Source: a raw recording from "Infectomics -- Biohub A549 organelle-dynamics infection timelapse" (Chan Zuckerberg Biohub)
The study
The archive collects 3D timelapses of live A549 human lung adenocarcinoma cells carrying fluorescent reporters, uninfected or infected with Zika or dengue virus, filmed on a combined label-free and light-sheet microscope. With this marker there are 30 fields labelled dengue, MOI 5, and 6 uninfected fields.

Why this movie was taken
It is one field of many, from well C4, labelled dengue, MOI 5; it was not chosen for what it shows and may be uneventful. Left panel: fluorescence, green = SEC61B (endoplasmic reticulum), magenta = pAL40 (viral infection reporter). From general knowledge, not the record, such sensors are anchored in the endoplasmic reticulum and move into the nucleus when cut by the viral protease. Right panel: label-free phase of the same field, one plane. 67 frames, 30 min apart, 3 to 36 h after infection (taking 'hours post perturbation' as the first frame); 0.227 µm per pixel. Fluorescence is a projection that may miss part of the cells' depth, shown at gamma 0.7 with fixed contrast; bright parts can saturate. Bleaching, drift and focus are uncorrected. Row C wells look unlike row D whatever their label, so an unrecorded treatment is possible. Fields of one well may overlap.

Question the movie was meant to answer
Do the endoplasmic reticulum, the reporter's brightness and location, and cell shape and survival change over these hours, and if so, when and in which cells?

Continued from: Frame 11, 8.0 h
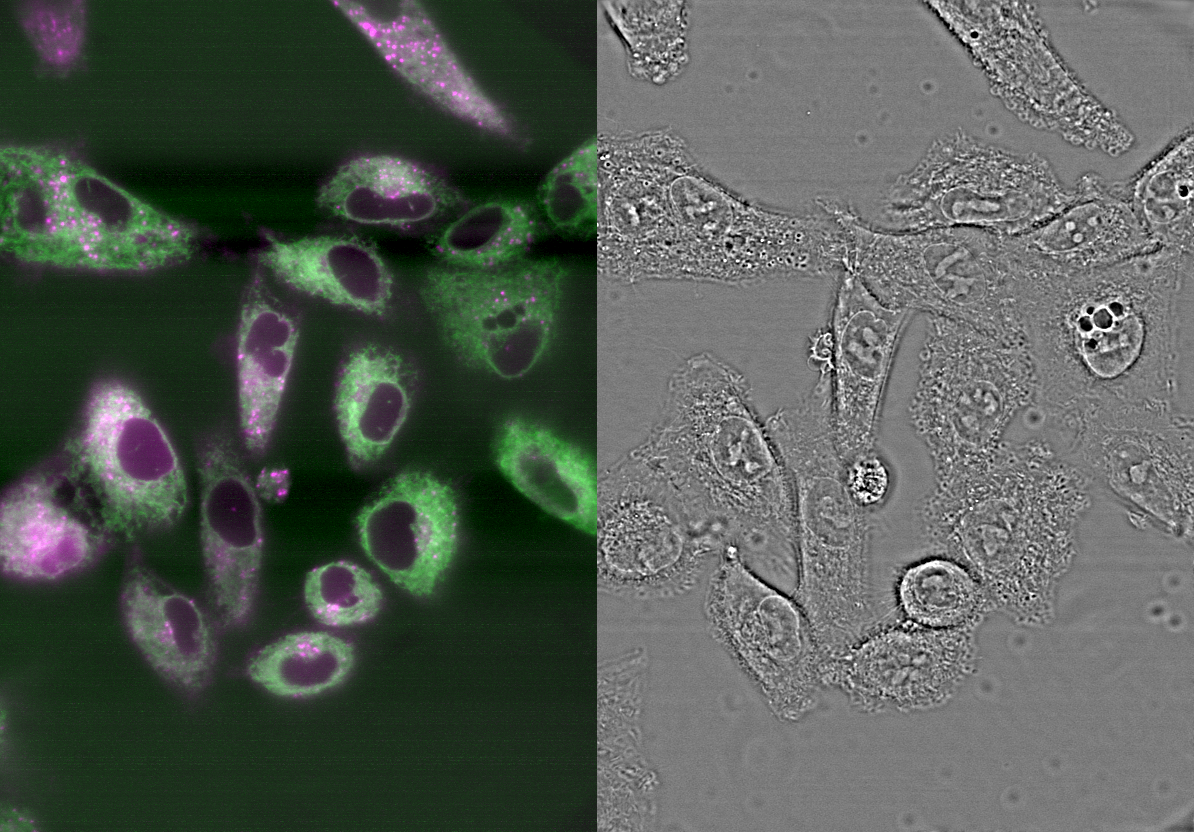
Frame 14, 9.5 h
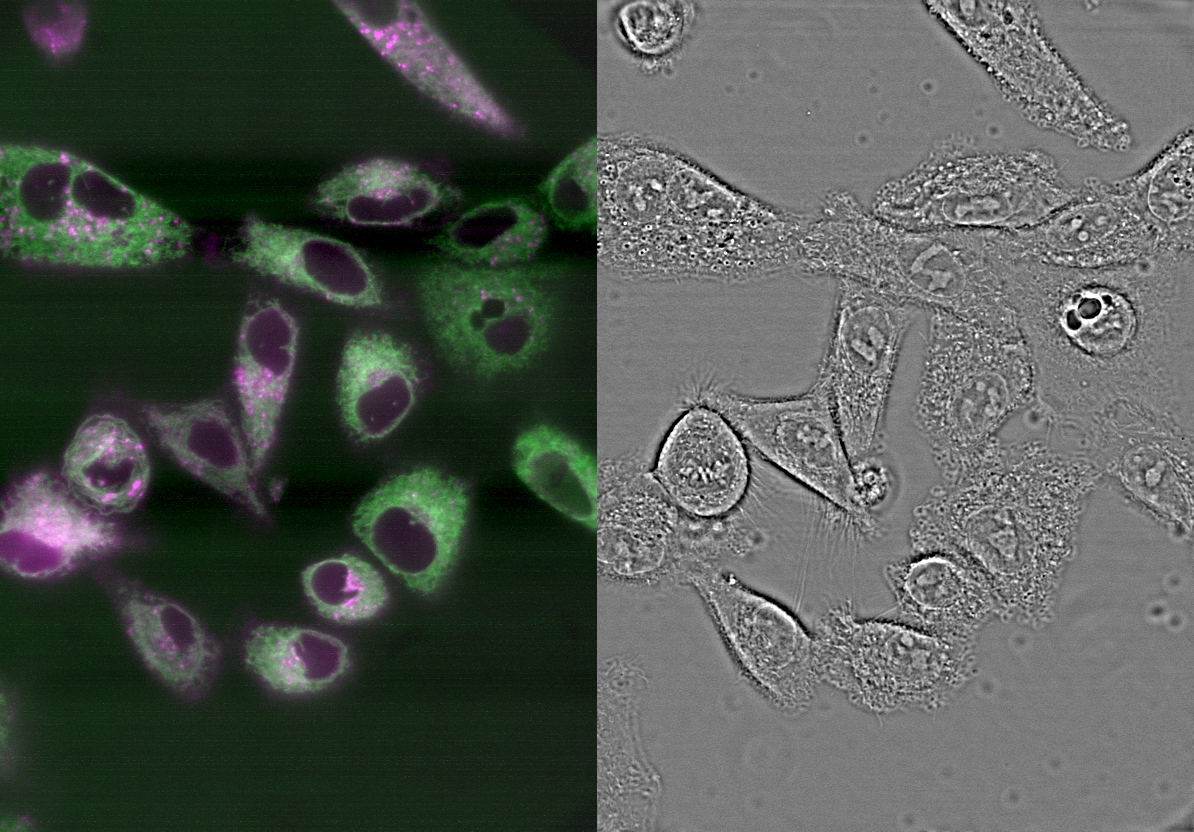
The reporter-rich cell left of centre has entered mitosis. Its SEC61B-lined nucleus gained internal ER folds by 9.0 h while reporter puncta gathered around it. By 9.5 h the cell had rounded on retraction fibres, its ER wrapped in concentric sheets around an ER-poor centre where phase shows a band, probably condensed chromosomes. Its strong nuclear reporter pool has largely gone, as expected when the envelope opens, so this is not a change in cleavage. The top-left cell has also rounded, but mitosis and death cannot yet be told apart.

The lower central cell released its lower end within 30 minutes, leaving fine fibres and becoming triangular. Perhaps its neighbour's rounding shifted the tension between them, though ordinary migration is possible.

The slower daughter from the 7 h division has flattened more, its reporter compacting in a nuclear notch, consistent with Golgi reassembly. The far-left cell's nucleus is now visible and reporter-rich, but with its earlier signal obscured this cannot be called a gain. Other nuclei show no clear rise.

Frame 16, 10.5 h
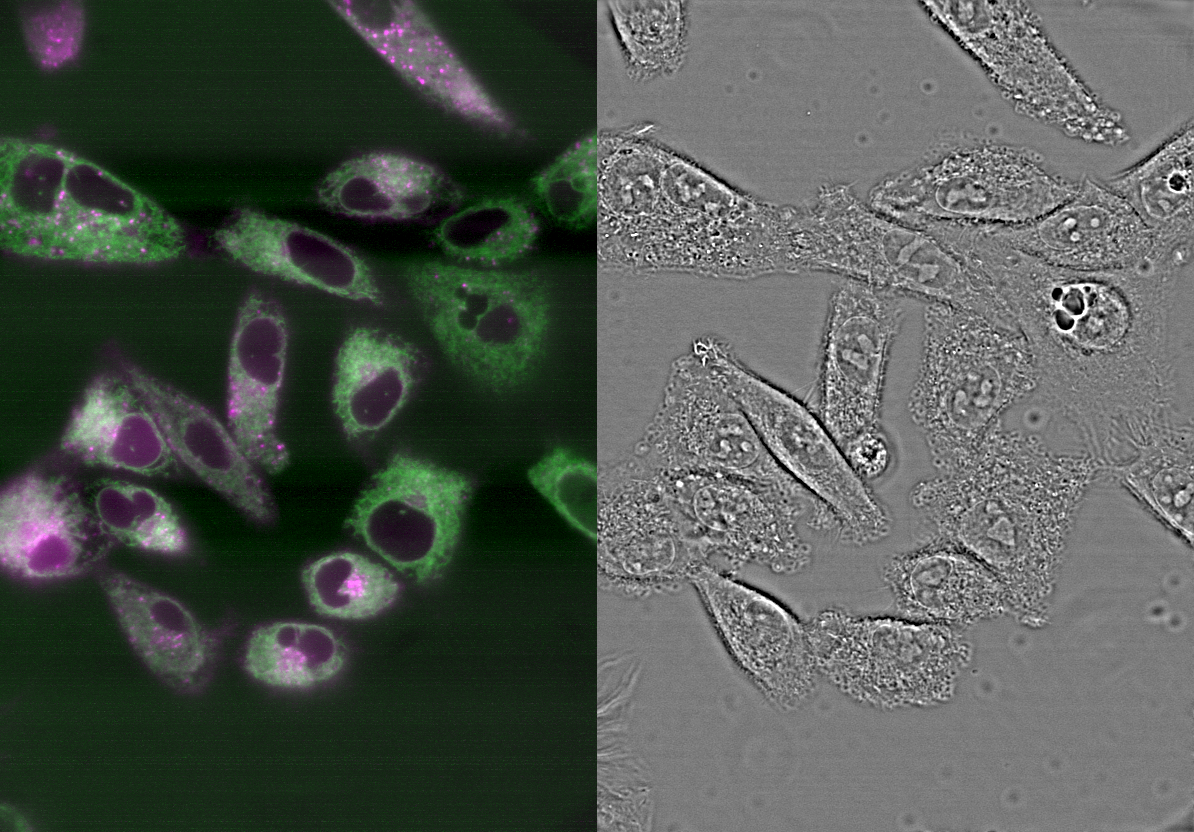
The reporter-rich cell left of centre has completed division. By 10.0 h two daughters had separated and begun to flatten, each with a SEC61B-lined, lobed nucleus and reporter clustered beside it. Over the next 30 minutes the upper daughter's lobes merged into a smooth oval, while the lower one's remain deeply notched. The upper nucleus also holds more diffuse reporter than its sister's. Because the mother's nucleus was already reporter-rich, re-import, perhaps unequal between sisters, explains this better than new viral cleavage.

The neighbouring triangular cell has stretched into a slender spindle along the upper daughter, probably re-polarising as the mitotic cell released and remade its attachments. The top-left cell has re-flattened, arguing against the death considered at 9.5 h; whether it divided cannot be seen at the edge.

The broad, flat cell keeps its vacuoles, and a similar phase-dark body has appeared in the cell at the upper right edge, so vacuoles may not be unique to one cell. Other nuclei show no clear reporter gain.

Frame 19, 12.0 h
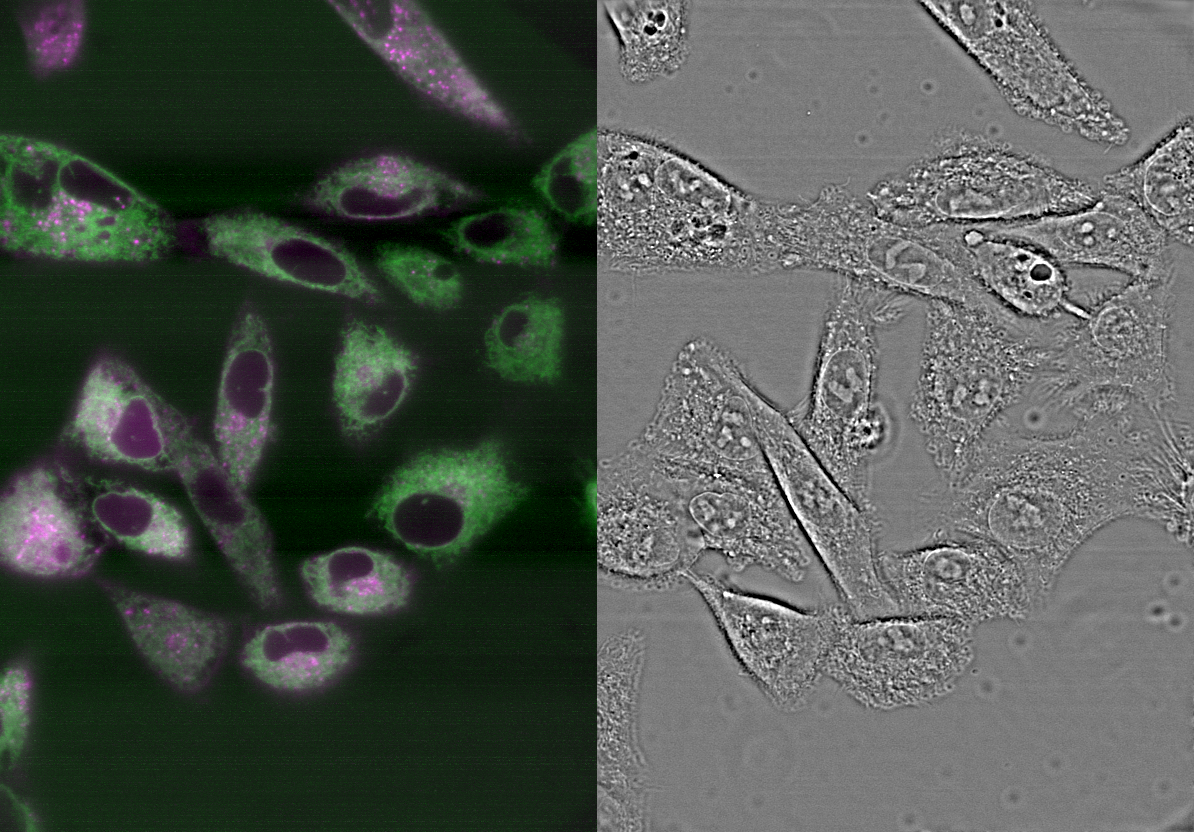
The broad, flat, vacuolated cell has divided, so its vacuoles do not mark a cell too stressed to cycle. By 11.0 h it had rounded on retraction fibres with its ER folded into curved sheets. At 11.5 h it was two blebbing bodies, and by 12.0 h the blebs had gone. The right daughter has flattened around a SEC61B-lined nucleus. The left is still compact and tapered, and its ER-free hole matches a phase-dark vacuole, so it is not a nucleus. The large vacuoles passed mainly to this daughter, probably by chance, as big endosomes cannot be shared evenly.

Similar vacuoles have now appeared in the large binucleate cell, among its reporter puncta and with ER gaps, and in the top-left cell. Vacuolation is therefore spreading to more cells, but infection, culture stress and treatment remain possible causes.

The deeply notched lower daughter from 10 h now has a smooth oval nucleus. The slender spindle cell has elongated further, probably migrating. No nucleus clearly gains reporter.

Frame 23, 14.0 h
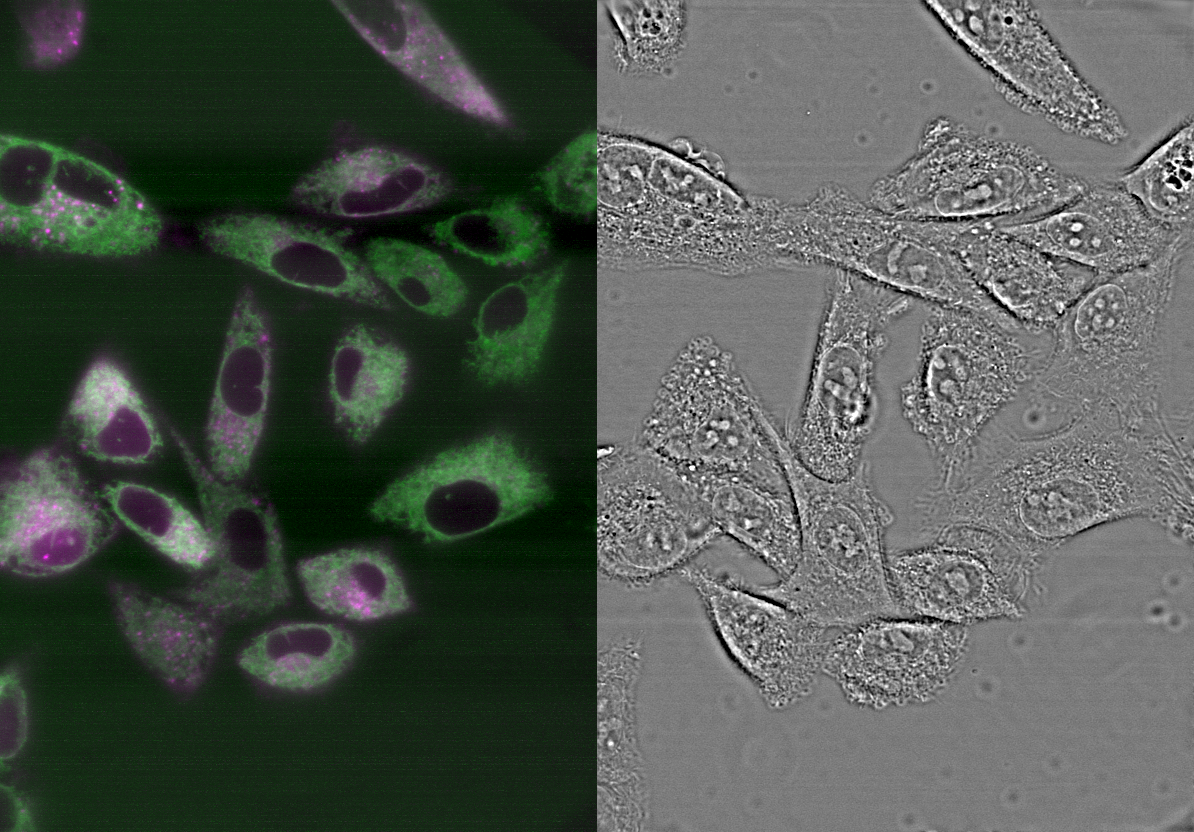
Vacuolation is proving reversible in some cells, so it is not simply progressive damage. The left daughter of the 11.5 h division lost its large vacuole by about 13 h while spreading late beside its sister, and a SEC61B-rimmed nucleus is now evident. The binucleate cell's big phase-dark vacuoles also disappeared within an hour and its reporter puncta thinned, perhaps through endosome fission, fusion or emptying; small blebs now line its upper edge. Meanwhile the cell at the upper right edge has filled with vacuoles, so the behaviour moves between cells without identifying infection.

The slender spindle cell has carried its nucleus downward and spread a broad lower end, leaving a thin tail between its neighbours, which strengthens the case for migration. In the cell right of centre, ER covered the nucleus at 13.0 h before it reappeared on the opposite side, probably repositioned by the cytoskeleton, as the cell never rounded.

The far-left cell's nucleus looks reporter-bright again, but it was partly covered at 12 h, so this may be unmasking. Other nuclei show no clear gain.

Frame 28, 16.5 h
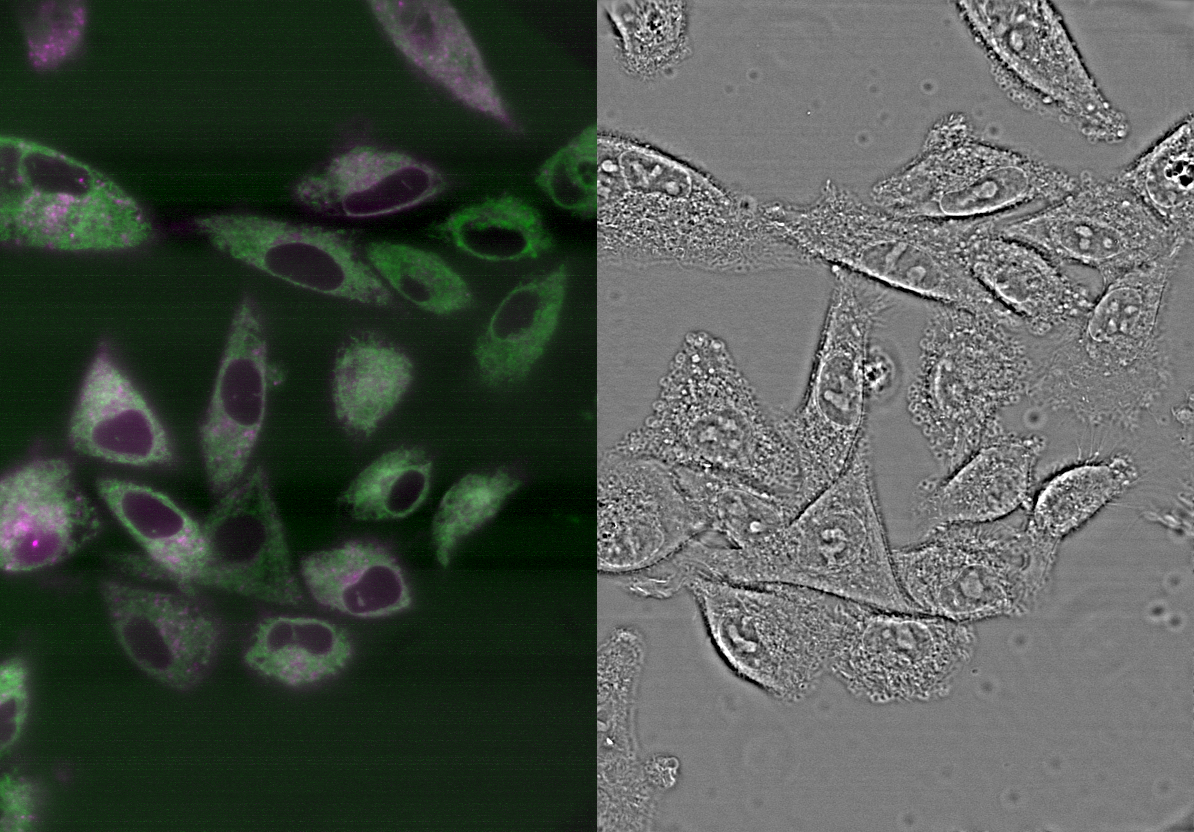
The large spread cell at the right of the group has divided, so at 16 h the cell cycle still runs. After staying flat through 15.0 h, it had rounded on retraction fibres by 15.5 h, with its ER wrapped around an ER-free centre where phase shows a chromosome-like band. At 16.0 h it was a strongly blebbing, ragged body with folded ER. That could have looked like death, but two separate daughters appeared by 16.5 h. The left one already has a SEC61B-rimmed nucleus; the right is still compact, its nucleus not yet resolved.

The migrating cell has retracted the thin tail between its neighbours and become triangular, releasing its rear attachment. In the cell to its right, the reporter mass moved against a notch in the nucleus and thinned, probably Golgi repositioning. The binucleate cell's vacuoles returned near 15 h and faded, again reversibly.

The far-left nucleus stays reporter-rich with a bright spot, but ER and reporter overlap it variably. No other nucleus clearly gains reporter, so protease activity remains undetected.

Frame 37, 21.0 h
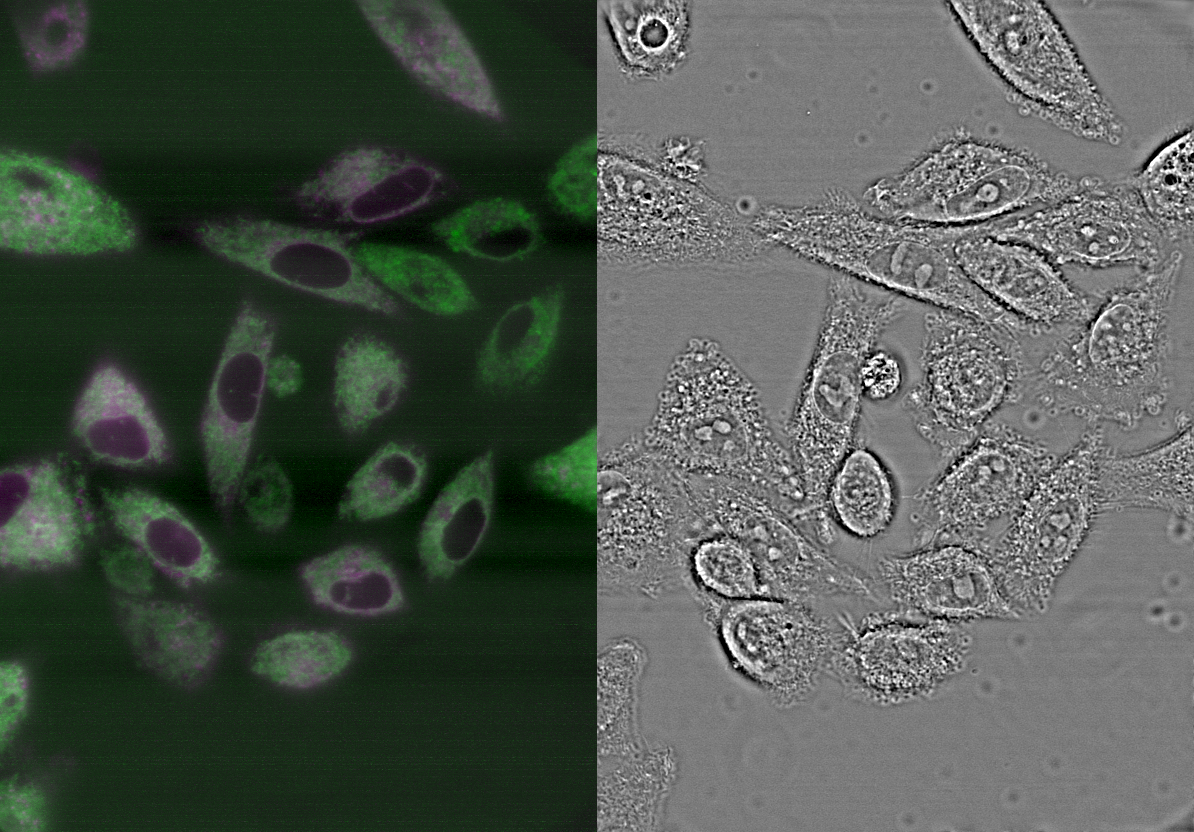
The migrating triangular cell has divided, so the cell cycle still runs at about 19 to 20 h. It was flat at 18.0 h and a smooth sphere with its ER drawn inward by 19.0 h; it was constricting at 19.5 h and had become two daughters by 20.0 h. By 21.0 h they sit on opposite sides of the elongated neighbour, so one has probably moved under or over it. Both remain rounded more than an hour later, slower to spread than most earlier pairs, perhaps because space is crowded or they are stressed.

The late daughter of the 16 h division has flattened into a spindle; its nucleus went from lobed to smooth by 19 h, again a passing post-mitotic stage.

The top-left cell has grown a large vacuole since 20.0 h, with a matching ER-free hole. ER now veils nuclei in the binucleate and two lowest cells, probably partly a focus change, so their nuclear reporter cannot be read. The far-left nucleus stays reporter-rich without a steady rise, and no other readable nucleus clearly gains.

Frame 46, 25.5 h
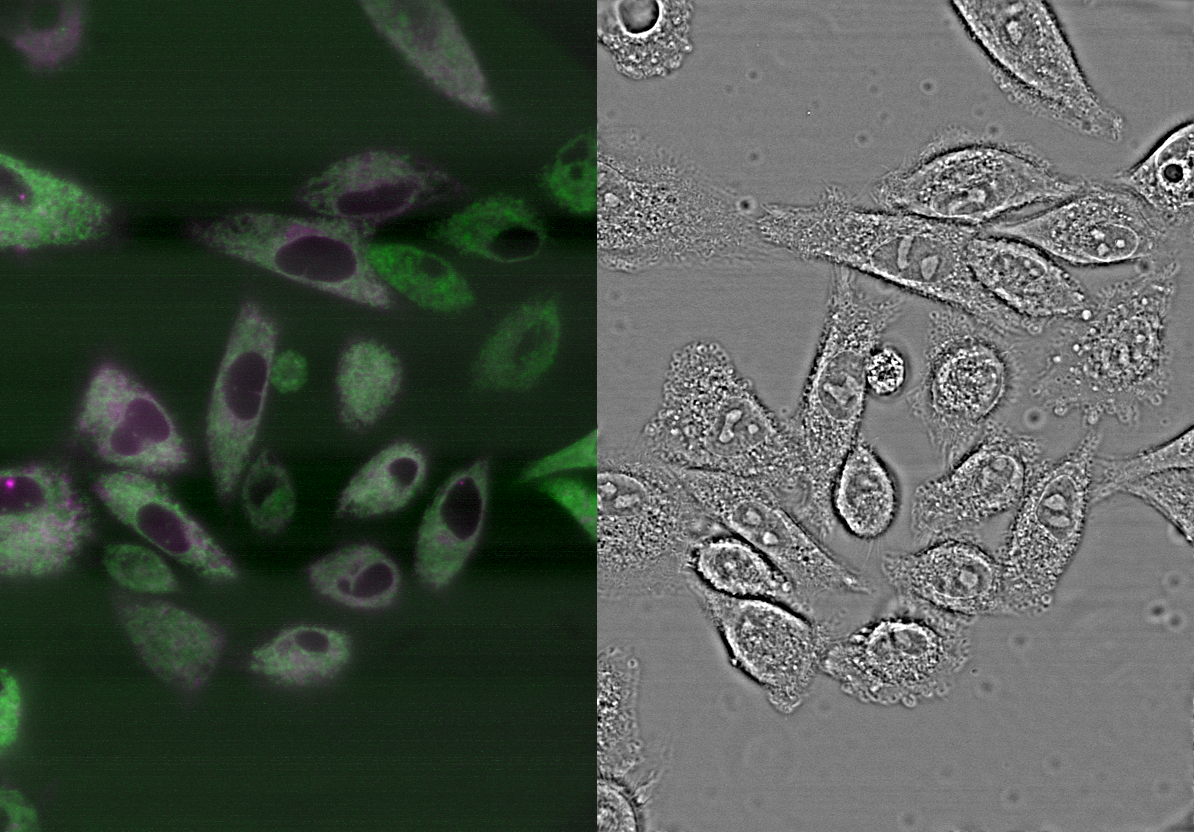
Divisions have become sparse: none is visible between 21 and 25 h, after regular divisions up to 20 h, although at 25.5 h a cell at the lower-left edge has rounded on retraction fibres, probably entering mitosis. Crowding, stress or infection may be slowing the cycle, but a chance lull is possible with so few cells. The last daughters are still compact over five hours after division; the one by the left group has only elongated, so their poor spreading is persistent.

Contraction is now reaching older cells too. The cell right of centre, a daughter of the 4.5 h division, draws in gradually until it is round on fine fibres, with ER covering its nucleus. Such slow rounding, with no furrow, fits weakening adhesion better than mitosis.

In the reporter-rich cell left of centre, the nucleus folds from about 23 h into a two-lobed shape around an ER-filled notch. No mitosis preceded this, so cytoskeletal pressure is probable.

The far-left cell carries intense, compact reporter spots at its nucleus, two at 22.5 to 23 h and then one, and the binucleate cell shows a smaller one by 25 h. Their diffuse nuclear reporter does not clearly rise, and a similar nuclear spot occurs in an uninfected field, so aggregates or overlying endolysosomes fit better than protease release.

The upper-right edge cell's vacuoles now form one large compartment, perhaps by fusion.

